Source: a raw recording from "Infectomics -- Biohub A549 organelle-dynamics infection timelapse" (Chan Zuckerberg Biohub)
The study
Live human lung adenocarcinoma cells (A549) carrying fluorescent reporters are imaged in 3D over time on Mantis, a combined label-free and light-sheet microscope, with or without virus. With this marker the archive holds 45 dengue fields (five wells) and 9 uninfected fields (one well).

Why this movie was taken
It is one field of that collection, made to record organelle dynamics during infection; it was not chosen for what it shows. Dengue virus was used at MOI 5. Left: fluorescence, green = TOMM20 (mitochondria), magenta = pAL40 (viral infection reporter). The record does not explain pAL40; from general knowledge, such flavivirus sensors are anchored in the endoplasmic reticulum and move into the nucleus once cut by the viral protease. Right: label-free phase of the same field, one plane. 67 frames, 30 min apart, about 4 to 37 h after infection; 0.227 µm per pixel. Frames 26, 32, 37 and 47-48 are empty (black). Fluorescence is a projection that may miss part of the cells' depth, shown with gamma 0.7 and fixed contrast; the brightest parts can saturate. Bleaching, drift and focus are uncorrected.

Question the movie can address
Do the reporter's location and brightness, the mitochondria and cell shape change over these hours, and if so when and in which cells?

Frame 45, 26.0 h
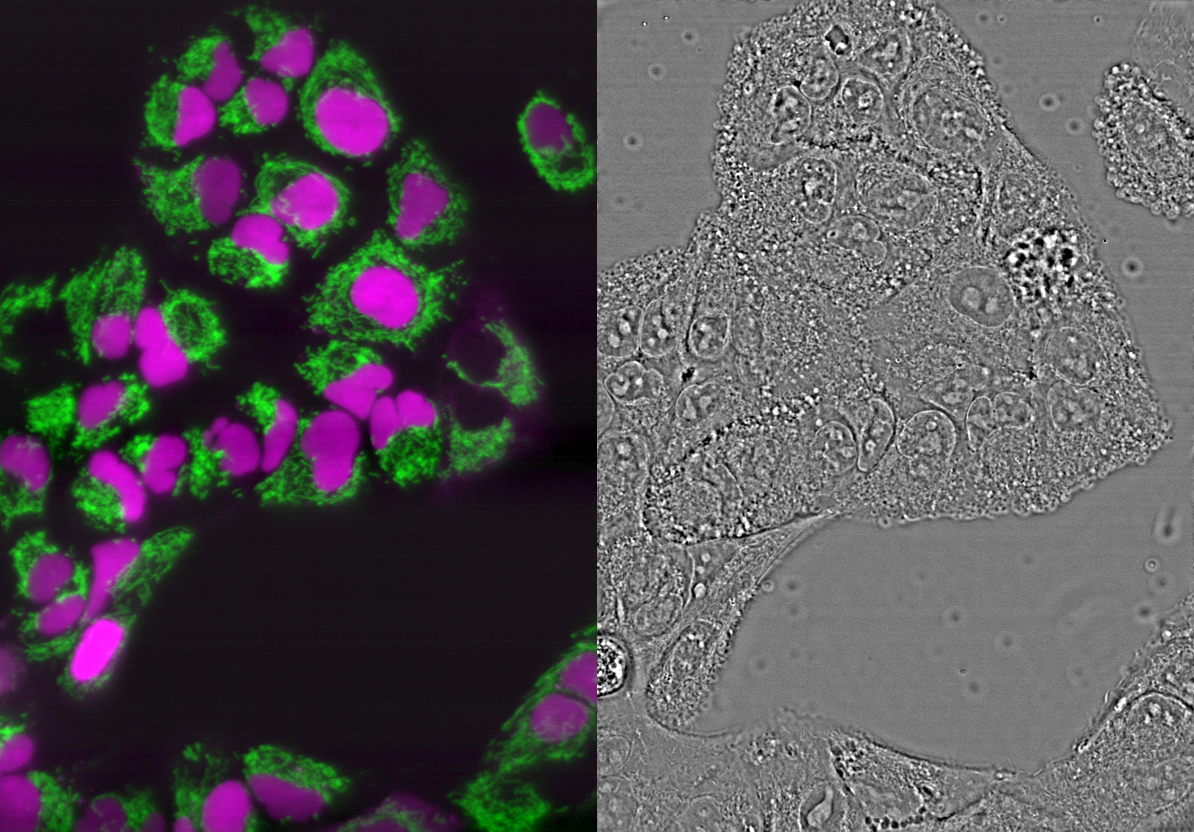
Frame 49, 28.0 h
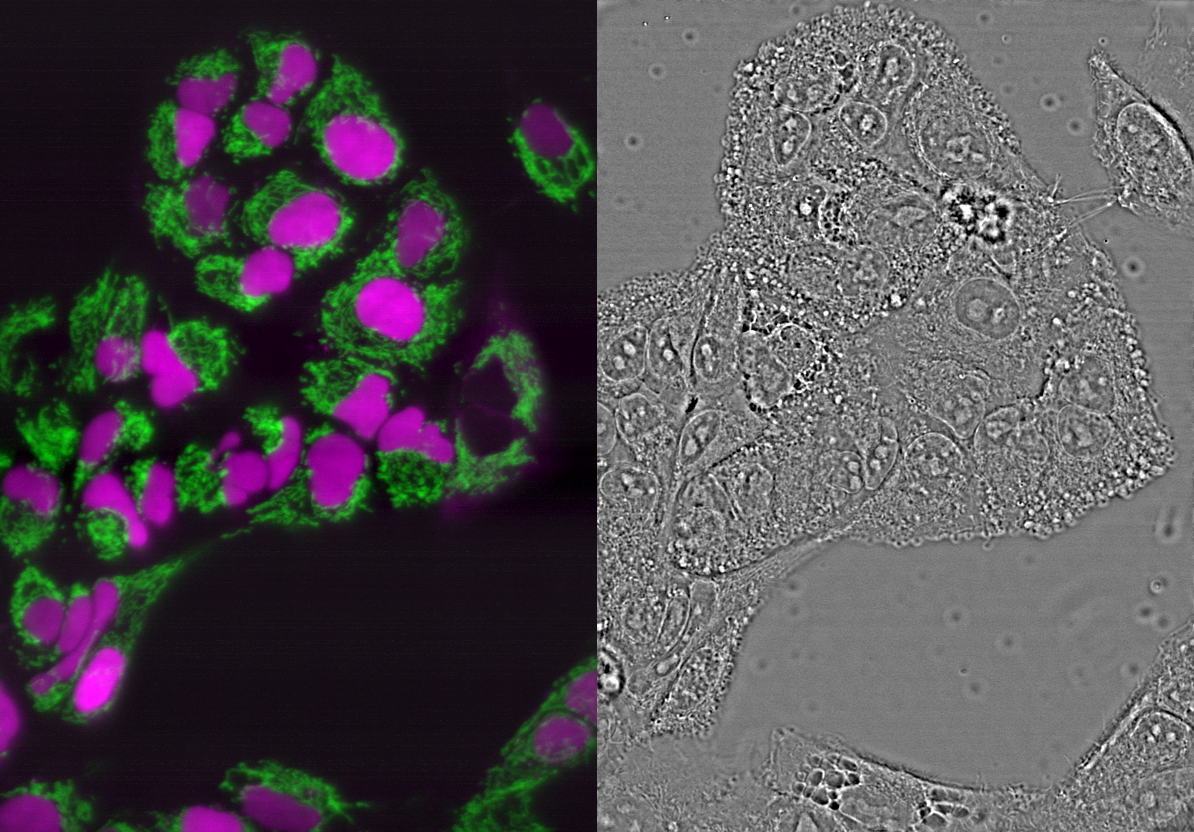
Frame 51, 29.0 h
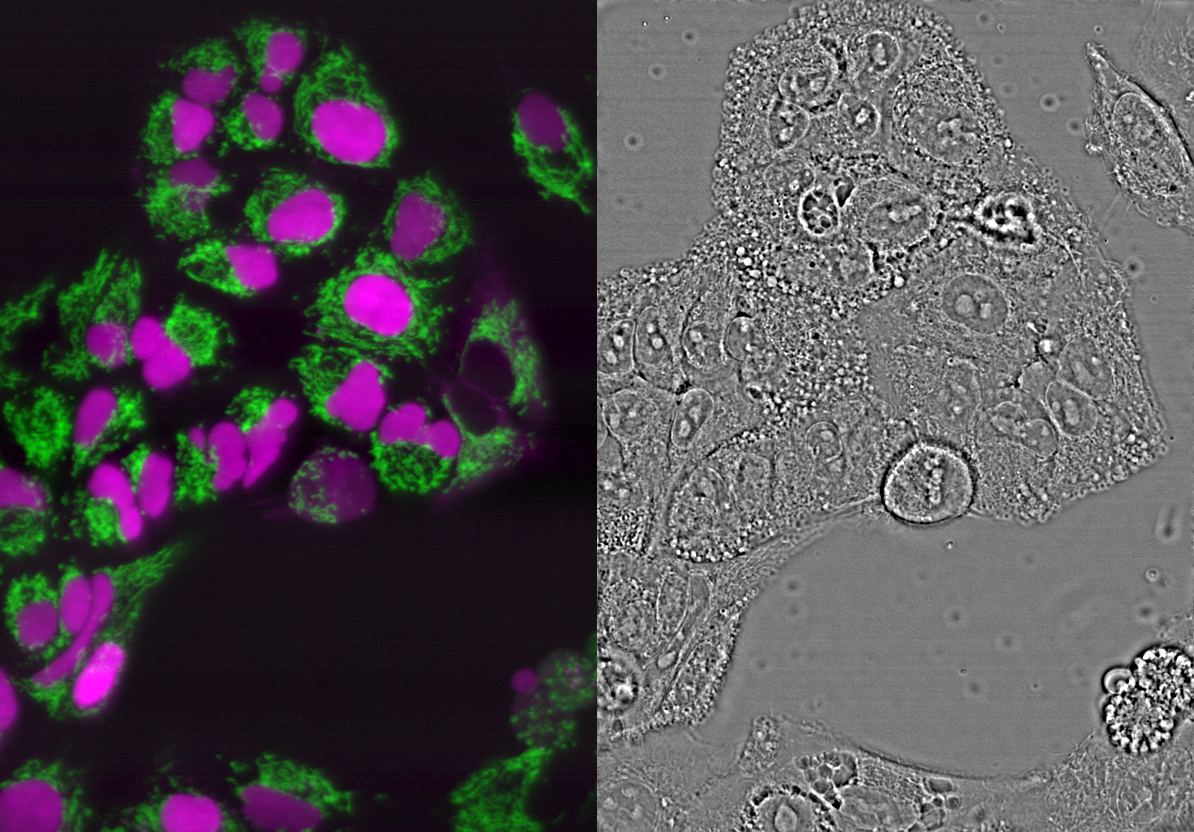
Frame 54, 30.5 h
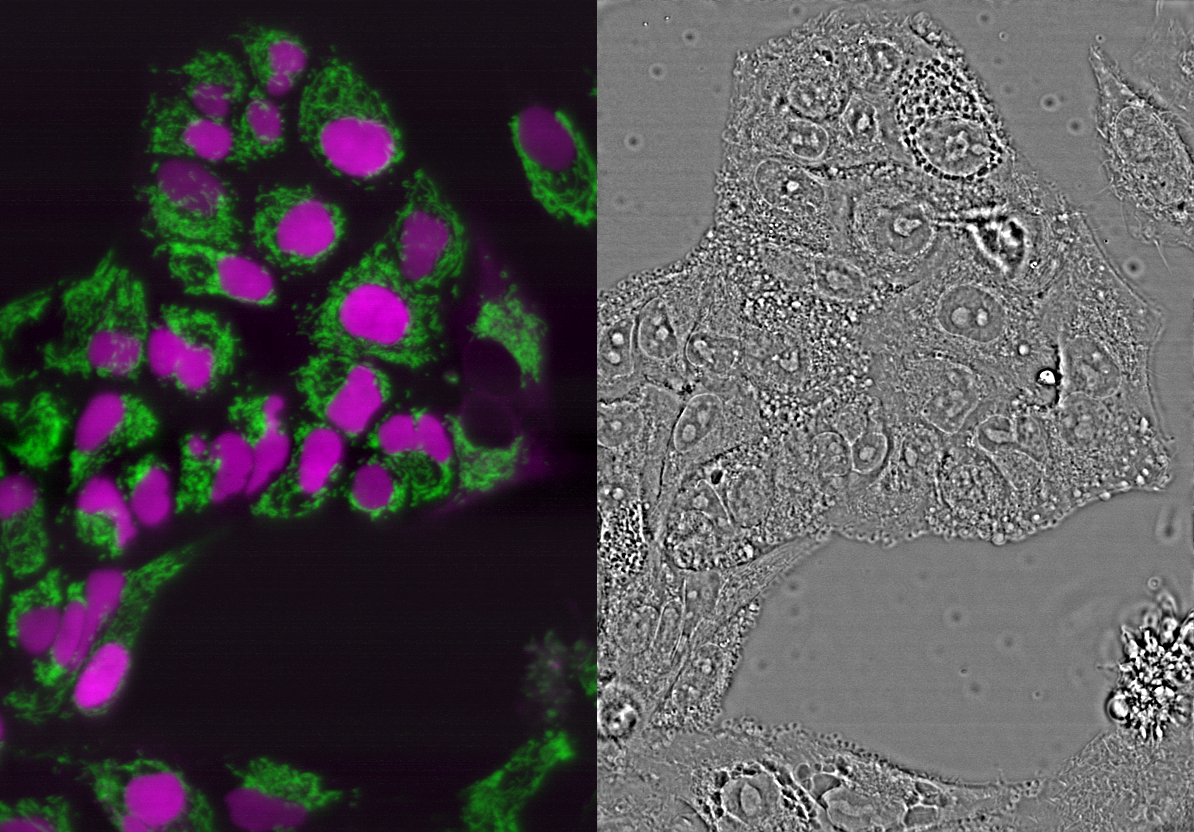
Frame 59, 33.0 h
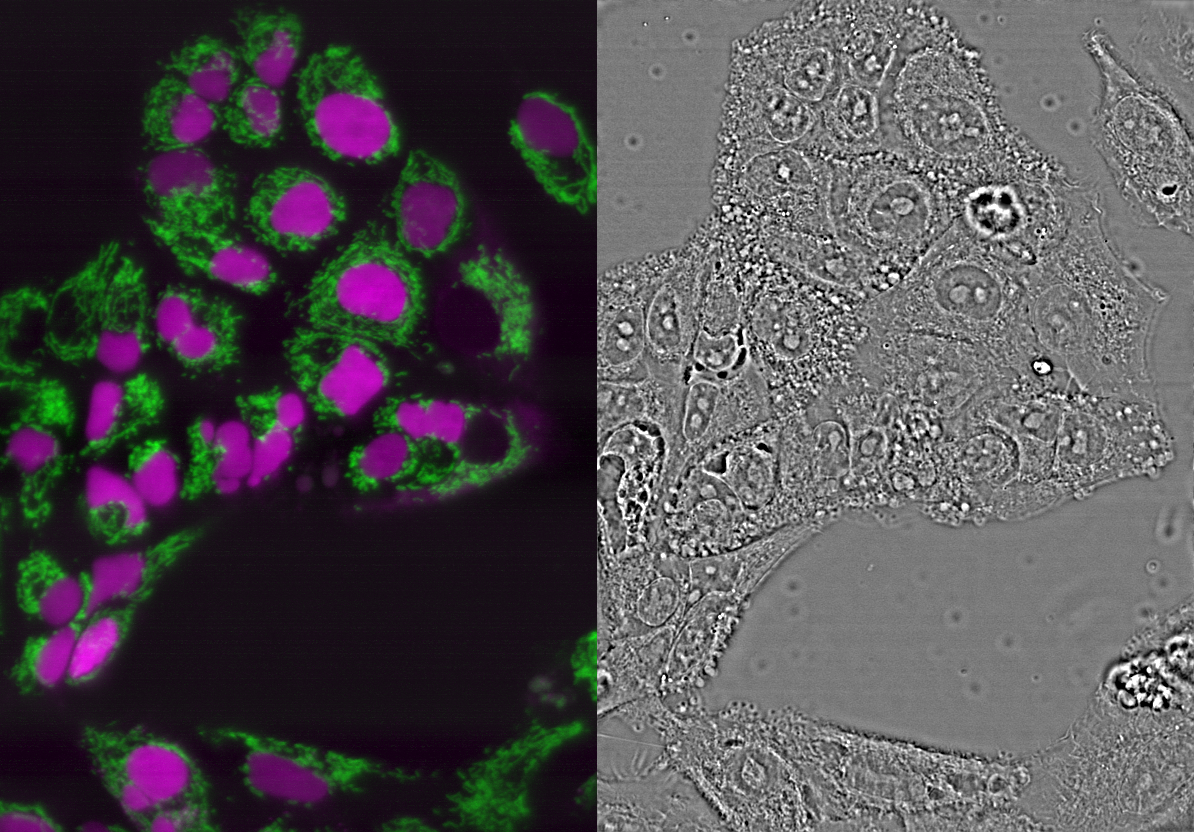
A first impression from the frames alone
A strongly activated cell fills with perinuclear vacuoles and clears them within about two hours. Seen: dark-outlined vesicle-like structures pack the cytoplasm at 29.5-31 h and are largely gone by 31.5-32 h. Its nucleus stays filled, its mitochondria stay threadlike and it survives to 37 h. Other cells show similar episodes at different times. Inference: this is a reversible discharge or fluid-handling event, such as macropinocytosis, swollen endolysosomes or ER, rather than a terminal cytopathic step. Fast clearance might reflect fusion with the plasma membrane and release of contents, possibly virus-related, but no frame shows release.

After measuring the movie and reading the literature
Dengue-infected cells fill with vacuoles, then lose them
About a day after dengue infection, some lung cells fill with watery bubbles, and in 9 of 14 sites followed by measurement these shrank away within a few hours, while no packed bubbles were recognised in three uninfected fields from a single well.

What is missing comes first. No marker identifies the vacuoles, the controls are fields of one well, the role of dying neighbours was not tested, and nothing tests release of contents.

The cell at the upper right of the island does fill with vacuoles and clear them: faint at 29.0 h, packed around the nucleus at 29.5-31 h, sparse at 31.5 h, gone by 32 h. Phase texture of its cytoplasm doubles from about 35 to 72 and returns to 36, while its nucleus and the field stay sharp. Defocus is thus unlikely; the phase image is one plane, so movement of vacuoles in depth cannot be excluded in each cell. No averaging or splicing is involved: the episode runs through consecutive frames. Mitochondria remain threads and the cell is still there at 37 h.

It is not a single odd cell. Fourteen sites in three dengue wells were followed. Eleven seemed to resolve by eye, and the vacuole count rose and at least halved in nine of those; two were not confirmed. Three still held vacuoles at the end, and one A3 cell died about f63. The clearest case, in B4, grows a honeycomb with bodies above 2 um and loses it by 30.5 h, with TOMM20 dropping and partly recovering as mitochondria lie in the walls. Strong screen hits number 7, 5 and 8 in the dengue movies and 0, 0 and 1 in the uninfected ones; all 14 uninfected candidates, inspected, are mitoses, debris or granules. Dengue hits include debris, and an automatic rise-and-fall rule did not separate the groups, so the contrast depends on unblinded inspection.

The best reading is reversible swelling of a watery compartment, with enlargement or merging in at least two cells. It is not itself a terminal step in most sites followed. Whether it is endolysosome, macropinosome or ER is open, and the first reader's 'discharge' is unsupported. Two alternatives stay serious. Eight of 14 sites peak at f49-51, just after the imaging gap at 47-48, which hints at a shared disturbance, although some began before it and controls show none. And a dead cell touches the target from 24.5 h on; BK virus work found vacuolation in neighbours of lysed cells.

Flavivirus vacuolation is known with Zika, read as paraptosis-like, and transient survivable vacuolation with BK virus. Live dengue ER imaging stopped at 20 h. What is left as new is the single-cell rise and loss within hours in dengue-infected cells; the main Zika paper could not be opened.

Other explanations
1. Vacuoles leave the single phase plane (about 5%): against, nucleus and field sharpness hold while cytoplasm texture halves; in B4 a separate projected channel changes in step. Other phase planes were not available, so this is not excluded cell by cell.
2. Ordinary A549 vacuolation, light dose or culture age (about 20%): against, candidates with 8 or more dark bodies number 26, 18, 28 in dengue and 3, 1, 10 in uninfected movies; with 10 or more, 7, 5, 8 and 0, 0, 1. I looked at all 14 uninfected candidates: mitotic cells, debris and granules, no packed vacuoles; the single one above 10 (A2 002002, f43) is coarse irregular granularity. For, controls are one well, and the counts include debris in the dengue movies, where more cells die, so the count difference alone overstates the case.
3. Shared disturbance near the frame 47-48 gap (about 15%): for, 8 of 14 sites peak at f49-51 across all three wells. Against, B4 starts at f46, main y770 at f45, others peak at f55-63, and controls show none.
4. Uptake of material from a lysed neighbour (about 25% as trigger): a dying or dead cell lies against the target from f42; not tested for the other sites.
5. First stage of paraptosis-like or methuosis-like death (about 15% as a sole account): against, most sites recover; for, one later death and three still vacuolated.
6. Reversible ER dilation (about 40%) versus endolysosome or macropinosome (about 50%): unresolved.

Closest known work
Nearest that I opened: PMC11581322 (passages). BK polyomavirus causes transient vacuolation in human kidney cells; early wave from 3 h mainly reversed by 36 h; vacuoles endo-/lysosomal; late wave in neighbours of lysed cells; little effect on death. Same: reversible, survivable. Different: unrelated DNA virus, MOI 100-1000 for the early wave, many hours long. Left as new: dengue, single cells followed, rise and loss within about 1.5-6 h.
PMC7508361 (passages): Zika in myoblasts, strong vacuolation with ER changes, read as paraptosis-like; cites Monel et al. 2017 (PMC5470047, could not be opened). Different: linked to death; no recovery in the passages read.
PMC9640912 (passages): live dengue reporter with ER marker over 20 h; ER signal rises. Different: no vacuoles in the passages returned; ends before the hours seen here.
PMC11496782 (opened): label-free phase of JEV-infected Vero cells; large dark perinuclear ER-derived convoluted membranes and static bulky structures. Different: not described as transient or watery. It is a reminder that dark perinuclear bodies in a flavivirus cell can be ER-derived.
Abstract only: PMC10803372, drug-induced endolysosomal vacuolation is rapid and reversible; PMC8121593, vacuolated monocytes after dengue exposure; PMC9267113, drug-induced methuosis in A549.

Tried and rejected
Counting dark minima per disc did not separate vacuoles from granule gaps. Dark area was dominated by debris and mitotic halos. A count of round, dark bodies with debris masked gave strong hits (10 or more) of 5, 8, 4 in dengue and 0, 0, 0 in uninfected movies; with a wider disc 7, 5, 8 and 0, 0, 1. It picks up the known cell but passes debris and misses partial episodes: a screen, not a rate. An automatic rise-and-fall rule failed as a discriminator: it passed all 14 uninfected candidates as well as most dengue ones (22 of 26, 15 of 18, 21 of 28), because moving cells and mitoses also rise and fall, and 5, 6, 5 dengue hits came before f40. The evidence therefore rests on sites followed individually and on inspection, not blinded. Went against: TOMM20 exclusion clear in B4, not in the target (phase-TOMM20 correlation 0.07-0.16 versus 0.15-0.32); enlargement weak in the target; 2 of 11 sites judged resolved not confirmed by the count. Not measured: per-cell rate, death risk, distance to dead neighbours.

